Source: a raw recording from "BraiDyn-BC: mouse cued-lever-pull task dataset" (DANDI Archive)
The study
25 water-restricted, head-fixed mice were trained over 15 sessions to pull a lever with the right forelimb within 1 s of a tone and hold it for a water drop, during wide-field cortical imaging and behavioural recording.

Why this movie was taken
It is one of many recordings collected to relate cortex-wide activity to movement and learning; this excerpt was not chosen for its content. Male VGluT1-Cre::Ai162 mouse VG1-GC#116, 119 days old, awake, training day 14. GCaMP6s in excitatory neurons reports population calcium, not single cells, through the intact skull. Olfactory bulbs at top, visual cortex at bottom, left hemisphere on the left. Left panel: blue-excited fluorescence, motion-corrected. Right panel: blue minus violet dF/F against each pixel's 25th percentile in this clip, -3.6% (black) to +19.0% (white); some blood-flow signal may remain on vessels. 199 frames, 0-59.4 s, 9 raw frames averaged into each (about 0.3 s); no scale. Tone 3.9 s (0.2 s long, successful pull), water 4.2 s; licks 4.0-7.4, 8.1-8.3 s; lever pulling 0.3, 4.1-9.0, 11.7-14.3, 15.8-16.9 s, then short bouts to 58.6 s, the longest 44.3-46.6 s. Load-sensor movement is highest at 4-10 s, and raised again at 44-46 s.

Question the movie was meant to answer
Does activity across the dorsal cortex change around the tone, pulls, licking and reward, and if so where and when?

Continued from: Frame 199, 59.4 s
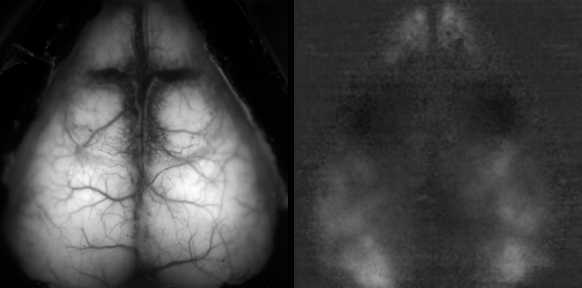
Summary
VGluT1-expressing excitatory neurons report pooled population calcium through GCaMP6s, and the cortex moved through short, mostly bilateral states, many lasting about 0.3 to 2 s. After a trough at 0.0 s, somatosensory cortex activated (0.6–0.9 s), then visual cortex (2.7 s), retrosplenial and frontal cortex (3.0 s), and a lateral somatosensory band with the olfactory bulbs (3.6 s), all before the tone. At 4.2 s, with pull and licking under way, frontal cortex joined the band. The resulting arcs were strongest at 4.5–4.8 s, then waxed and waned while hindlimb–trunk and parietal cortex stayed active, fading gradually after 9.3 s. Later activity needed no tone, water or logged licks. Somatosensory cortex and bulbs rose around uncued lever bouts (for example 12.3, 32.4, 40.5, 45.3 and 55.5 s), frontal-to-somatosensory arcs formed at 20.7 s and collapsed by 21.6 s, and visual cortex flashed at 28.5, 30.6, 39.3 and 42.3 s. Limb feedback, whisking, sniffing, posture and arousal are likely drives that cannot be separated here; residual blood-flow signal inflated some rises along vessels.

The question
Partly. Activity changed around the cued action: lateral frontal and motor cortex joined somatosensory cortex on both sides by 4.2 s and peaked near 15% at 4.5 s, with face and forelimb somatosensory areas near 18%; frontal activity had faded by 9.0 s. The left forelimb-area focus stayed high slightly longer and flared more at 7.5 s, so right-forelimb feedback may contribute. Uncued pulls gave the clearest repeated relation: in all 15 bouts starting between 11.7 and 54.8 s, the probable forelimb somatosensory areas rose across bout onset on both sides (about 6 percentage points on average), as did the bulbs (about 5), while frontal and visual cortex showed no consistent change. Some rises began before logged onset, so preparation, feedback and wider body movement are not separated. Strong frontal recruitment was greatest with the cued pull and licking, reaching about half that level at most later (20.7, 39.9 s). However, the lateral band and bulbs rose before the tone (3.6 s). Tone, pull, licking and water overlap within 0.3 s in a single trial, so tone- and reward-specific responses cannot be separated.

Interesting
1. Visual cortex flashed on both sides, mostly within 0.3 s, without any logged event (2.7, 28.5, 30.6, 39.3, 42.3 s). Frontal cortex followed 0.3–0.6 s later at 3.0, 39.9 and 42.6 s, but barely after 28.5 and 30.6 s, and the somatosensory-plus-bulb phase did not follow the 42.3 s flash. This could be arousal, eye movement, unrecorded visual input or corticocortical spread. Confidence is high for the flashes, moderate for the frontal lag and low for mechanism. Test the order against shuffled data across sessions, with pupil, eye and face video and a dark control.

2. Olfactory bulbs rose with somatosensory cortex around lever bouts, their peaks often about 0.3 s later (32.7, 48.9, 55.8 s). Sniffing coupled to body movement or whisking could explain this. Confidence is high for the association in this clip and low for sniffing. Record respiration and whisking, and image bulbs after naris occlusion.

3. Somatosensory activity sometimes ringed a dim centre, perhaps barrel field (26.7, 45.3, 52.5 s), which filled at 48.6 s and, mainly on the left, at 55.5 s. Limb and body input without whisker drive, or local inhibition, could cause it. Confidence is moderate for the pattern and low for its identity. Map barrels by whisker stimulation, trim whiskers, and image interneurons.

